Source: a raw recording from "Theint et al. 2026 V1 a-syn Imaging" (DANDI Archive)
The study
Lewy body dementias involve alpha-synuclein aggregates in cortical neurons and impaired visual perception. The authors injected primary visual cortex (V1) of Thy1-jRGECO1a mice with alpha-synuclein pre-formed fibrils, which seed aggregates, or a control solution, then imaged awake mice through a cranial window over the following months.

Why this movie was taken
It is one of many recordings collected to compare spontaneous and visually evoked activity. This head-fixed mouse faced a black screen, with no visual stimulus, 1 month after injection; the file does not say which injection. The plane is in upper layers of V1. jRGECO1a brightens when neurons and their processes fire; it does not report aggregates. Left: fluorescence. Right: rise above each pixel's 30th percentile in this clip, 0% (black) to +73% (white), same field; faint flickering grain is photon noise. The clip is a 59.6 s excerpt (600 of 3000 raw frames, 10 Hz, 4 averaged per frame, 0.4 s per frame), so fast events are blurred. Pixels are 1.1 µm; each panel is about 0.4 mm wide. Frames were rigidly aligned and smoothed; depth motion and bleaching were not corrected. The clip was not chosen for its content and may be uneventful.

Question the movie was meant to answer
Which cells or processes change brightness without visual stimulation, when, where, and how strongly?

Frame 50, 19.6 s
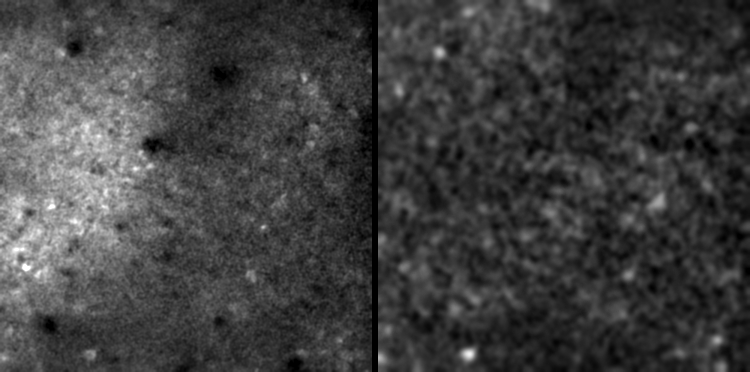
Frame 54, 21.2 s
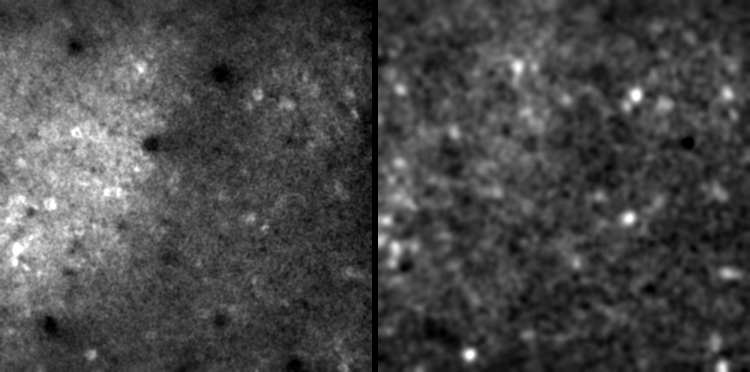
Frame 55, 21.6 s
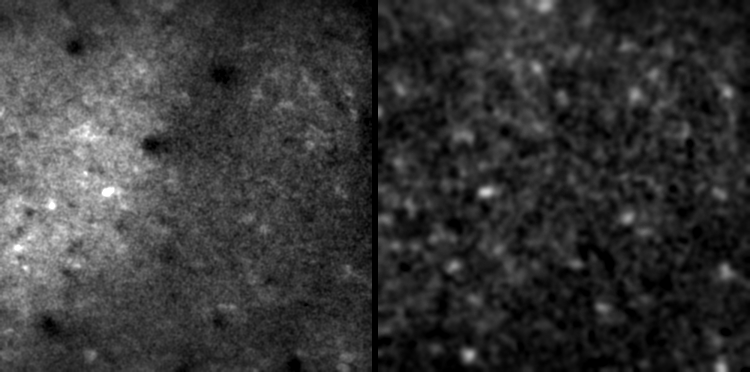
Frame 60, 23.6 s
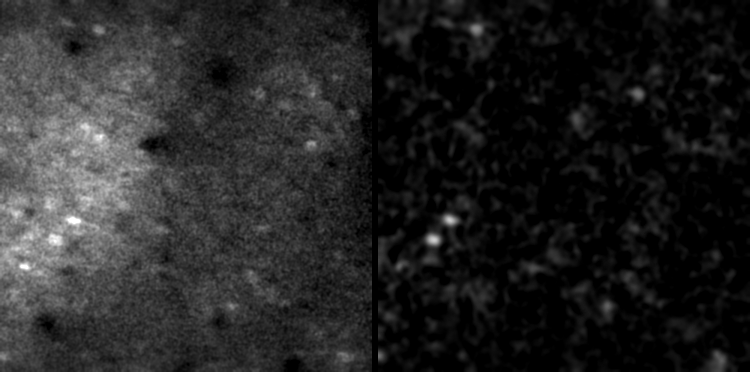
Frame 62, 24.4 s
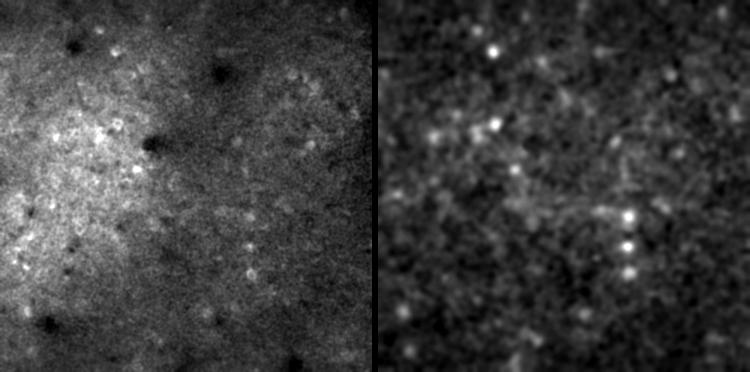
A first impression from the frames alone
Two strong surges 38 s apart light the same local pattern, including the same hooked band. At 20.4 s and again at 58.0 s the close-ups show matching parts: a neuron with a short band hooking away from its lower side, and a pair of neurons further down at the same relative positions. The two adjacent ring neurons that dominate at 58.4-58.8 s lie where that neuron and band were. The notes count 17 of 30 cells shared between the surges, against about five by chance. A recurring spatial pattern that includes a process-like element suggests a preferred ensemble recalled by strong shared drive (inference). The main rival is that both surges displaced the plane in a similar way, exposing the same cells and the same neurite. The band may also just be the second ring neuron, out of focus.

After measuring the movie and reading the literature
Two bursts 38 s apart lit the same neurons
In one mouse facing a black screen, two brief field-wide brightenings 38 seconds apart lit 18 of the same neurons (of 32 and 33 active; about 4 expected by chance), though slight tissue movement accompanied both and could explain part of the match.

Two tests that would settle this could not be run: a depth check against a z-stack or inert label, and a comparison with running, whiskers or pupil. What follows is limited to one pair of episodes in one clip.

An awake mouse facing a black screen showed brief field-wide brightenings of visual cortex at 20.0-20.4 s and 58.0-58.4 s. The reader said that the same local pattern returned, and it did. Of 257 cells, 32 and 33 were active and 18 were shared, against 4.1 by chance. Among 9,730 window pairs the largest excesses are at this pair, and none of eight other rises shares these cells beyond chance. The excess survives matching for firing rate and choosing cells from the rest of the clip, and holds in both halves of the field.

The details hold less evenly. Two neighbouring cell bodies in the upper cluster respond both times, one of them otherwise silent. The lower pair also brightens at other times. The hooked band is faint, though its three brightest frames do fall in the surges. Its near part is the second cell body and the rest lies on a structure visible at rest. I would not call it a neurite.

Could both surges have shifted the tissue in the same way? In part, yes. Away from bright cells the two surges share a texture that also appears in displaced frames. One structure measure falls at both peaks and a steady cell dims. With the strictest exclusion of movement-sensitive cells only one shared cell is left, which is not significant. On the other side, dark holes stay sharp at the peaks and blur in the frames that follow the first surge, 0.8-3.6 s later. Eleven shared cells are not lit during that displacement, against 1.8 expected, and the two cluster cells fade like calcium. Removing displaced-frame images lowers the match only a little. I put real activity as the main cause at about 70%.

The cause of the shared recruitment is untested. Movement or arousal onset is plausible, but the second surge comes so near the end of the clip that little can be seen after it. Two events cannot tell a stored ensemble from a shared input. One of five other movies gave a weak overlap, three gave none and one could not be tested.

Recurring spontaneous groups in awake mouse visual cortex are established (PMC8376248), and movement artefacts of this kind are documented (PMC7318612). The source paper could not be opened. This is a real but ordinary example.

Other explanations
1. Similar plane displacement explains the whole match: about 15%. A shared component is shown; against it are the normal focus measure at the peaks, the 11 shared cells not lit when displaced, and cells A and B being dark then.
2. Generic excitability, the most active cells lighting up in any large rise: about 5% as the full account; the rate-stratified null and the 8 other rises with no excess count against it.
3. Within the real-activity account, a stored ensemble versus a common movement or arousal input: cannot be separated with two events.
4. Noise or choosing the best pair: under 3%.
5. Unresolved mixture of 1 and real activity in about equal parts: the remaining roughly 8%.
Band: second cell body plus a neighbouring resting structure or blur, about 75%; a neurite, about 25%.
DATA PROCESSING: averaging 4 raw frames, smoothing and excerpting cannot create a match 38 s apart, but they merge events within 0.4 s, blur order and make a band look continuous. Rigid alignment leaves depth and non-rigid shifts, which could produce part of the match. The single imaging plane is not a projection. The clip ends 1.2 s after frame 147, so what followed the second surge is barely seen. Repeated frames are excluded by r of only 0.27-0.40; saturation is 0.06% of pixels.

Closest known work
Nearest: PMC8376248 (Long-term stability of cortical ensembles, eLife 2021; passages opened). Same: spontaneous coactive groups of layer 2/3 neurons in awake mouse V1, beyond shuffles, with locomotion correlations examined. Differs: GCaMP6, many events over weeks, no fibrils. Left as new: only one more example, in jRGECO1a, with a strong match of two surges.
PMC8643497 (alpha-synucleinopathy, somatosensory cortex; passages opened). Same: fibril model, awake two-photon, more correlated activity with whisking. Differs: region, injection site, nine months; our mouse's injection is unknown.
PMC7318612 (z-motion correction; passages opened). Same: axial shifts of several microns in mouse V1 during locomotion mimic activity. Differs: synaptic boutons, vessel reference channel.
PMC11015011 and PMC9197391: abstracts seen in searches only.

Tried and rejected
Repeated frames: rejected. Effect confined to the dim half: rejected. Any large rise gives the pattern: rejected for cells. At image level this is weaker than I first put it: frame 62 still matches 146 at r=0.185 in the dim half (99.6th percentile), against 0.049 in the bright half, and frame 54 matches 146 at 0.147 (99th percentile). Whole match from focus change: not supported, part of it is. Overlap of darkened pixels: ambiguous, since background subtraction makes dark rims; replaced by the test away from bright pixels. Excluding cells lit at 149-150 as well leaves 7, 4 or 2 shared (1.2, 0.7, 0.3 expected), but also removes decaying calcium signals. Checks failed partly or wholly and were rerun in a check. Not available: raw 10 Hz frames, z-stack, second label, pupil, running.

